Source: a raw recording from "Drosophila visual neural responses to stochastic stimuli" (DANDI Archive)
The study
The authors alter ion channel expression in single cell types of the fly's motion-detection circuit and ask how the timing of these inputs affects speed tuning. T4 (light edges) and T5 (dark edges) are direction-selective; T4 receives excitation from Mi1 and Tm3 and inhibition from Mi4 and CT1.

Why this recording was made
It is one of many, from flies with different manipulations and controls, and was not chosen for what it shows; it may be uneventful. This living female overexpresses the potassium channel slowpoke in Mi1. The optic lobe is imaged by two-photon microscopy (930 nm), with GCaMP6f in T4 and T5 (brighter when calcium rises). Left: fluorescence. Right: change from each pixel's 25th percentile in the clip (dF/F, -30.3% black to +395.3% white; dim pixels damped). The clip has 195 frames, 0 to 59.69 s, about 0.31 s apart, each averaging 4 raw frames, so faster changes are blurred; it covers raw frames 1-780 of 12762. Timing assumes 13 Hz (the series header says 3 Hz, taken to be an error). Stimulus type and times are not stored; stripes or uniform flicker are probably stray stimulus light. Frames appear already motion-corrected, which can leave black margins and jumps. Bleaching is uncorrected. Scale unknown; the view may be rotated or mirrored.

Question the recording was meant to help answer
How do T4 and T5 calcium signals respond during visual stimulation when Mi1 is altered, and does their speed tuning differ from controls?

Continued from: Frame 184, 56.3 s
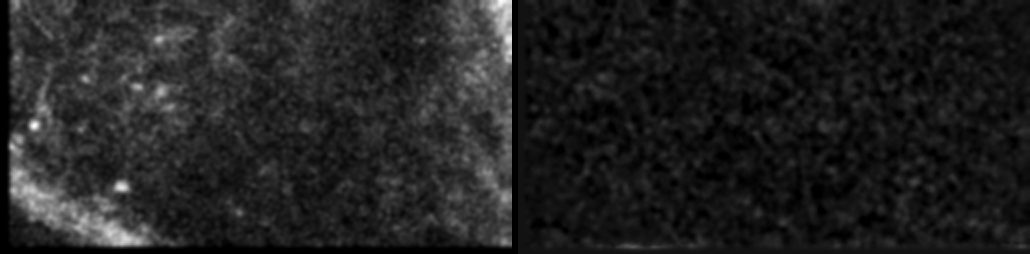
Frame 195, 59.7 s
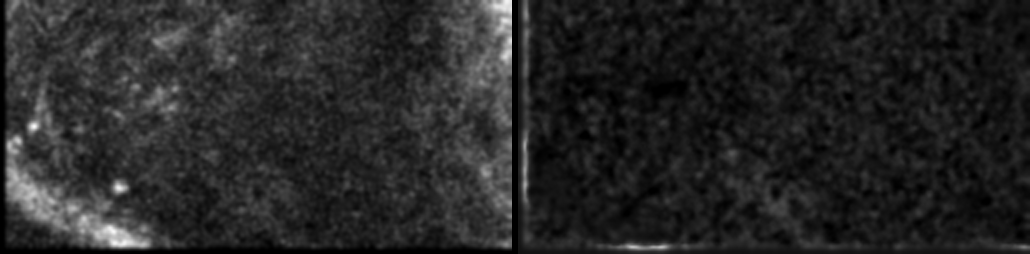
T4 and/or T5 neurites start a fifth calcium episode as the clip ends. The cells stay quiet through 58.8 s. At 59.1 s a low patch rises at the field margin in both dF/F and raw GCaMP6f. At 59.4 s it becomes a bright streak slanting inward, well above the resting grain, and by 59.7 s a diffuse haze lies further in. Such a haze would fit weak calcium rises in many fine neurites.

This repeats the start of the first episode: the same margin site, then a slanted streak, moving inward, 48 s later. Tissue near this margin was also crossed at about 23, 35 and 47 s, so passages there come roughly 12 s apart whichever way they run. The uniform background is rising again, as in the first and third episodes. A set of four stimuli, light and dark edges in two directions, may therefore be starting over, and four of the five other flies become active at 58.8 to 59.7 s too.

With stimulus speed unknown and no matched controls, this minute cannot show whether slowpoke in Mi1 alters speed tuning.

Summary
T4 and T5 turn the relative timing of signals from neighbouring points in visual space into direction-selective calcium responses. T4 depends on Mi1 excitation, which extra slowpoke probably shortens or weakens; T5 takes its main input elsewhere.

The labelled neurites mostly rested until 10.8 s, then became active in five brief episodes: about 11.1–13.5 s, 23.1–26.5 s, 33–35 s, 45.5–50 s and from 59.1 s to the end. Within episodes, activity passed between neighbouring branches within a frame or two: inward from the field margin in the first, second and fifth, outward toward it in the third and fourth. The strongest response, at 34.5 s, exceeded the dF/F scale and lost over half its signal in 0.3 s. A separate far group was active only in the second and fourth episodes, one site staying up for about 3 s each time.

The episodes are probably visual responses. Five other flies, including a driver-only control, become active at nearly the same times, although the control is weak and shows no clear fifth episode. A uniform background, probably stray screen light, rises around the first, third and fifth episodes and falls around the second and fourth. Light and dark edges crossing retinotopic columns in turn would explain this.

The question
The movie answers the first half partly and the second not at all. With slowpoke overexpressed in Mi1, T4 and/or T5 neurites still produce strong, local, brief calcium rises (11.1–13.5, 23.7, 34.2–34.5 and 45.5–47.1 s) and return to rest between them. If rising background marks light edges, the strong response at 34.5 s is probably in T4, so altered Mi1 does not abolish it. That identity is inferred, not labelled. The one control seen responds more weakly in its view, but its signal is dimmer and its imaging plane differs, so the two cannot be compared. Speed tuning needs known stimulus speeds and matched controls. Frames 0.31 s apart also blur the timing differences that slowpoke might cause.

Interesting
1. Activity ran inward, inward, outward, outward and inward again, while the background light alternately rose and fell. Passages near the field margin came about 12 s apart, and the fifth repeated the first after 48 s. This could be a set of light and dark edges in two directions. Confidence is high for shared timing, moderate for edge polarity. Test: align to stimulus records and map preferred directions.

2. The far group answered only when the background fell, whichever way activity moved in the main group. It is probably T5, perhaps in the lobula or in other lobula plate layers. Its roughly 3 s response outlasted the brief signals elsewhere, which could reflect sustained input, slow calcium clearance or another compartment. Confidence is moderate for selectivity, low for cause. Test: repeat with T4-only and T5-only lines and a calcium-independent red marker.

3. Episodes moving outward began with weak, widespread activity near the persistent spots before a few branches dominated, whereas inward ones began at compact sites at the margin. Columns entered from outside the view may explain this, or differently tuned subtypes may be recruited. Confidence is moderate for the pattern, low for cause. Test: image a wider field and analyse the remaining raw frames for repeats.

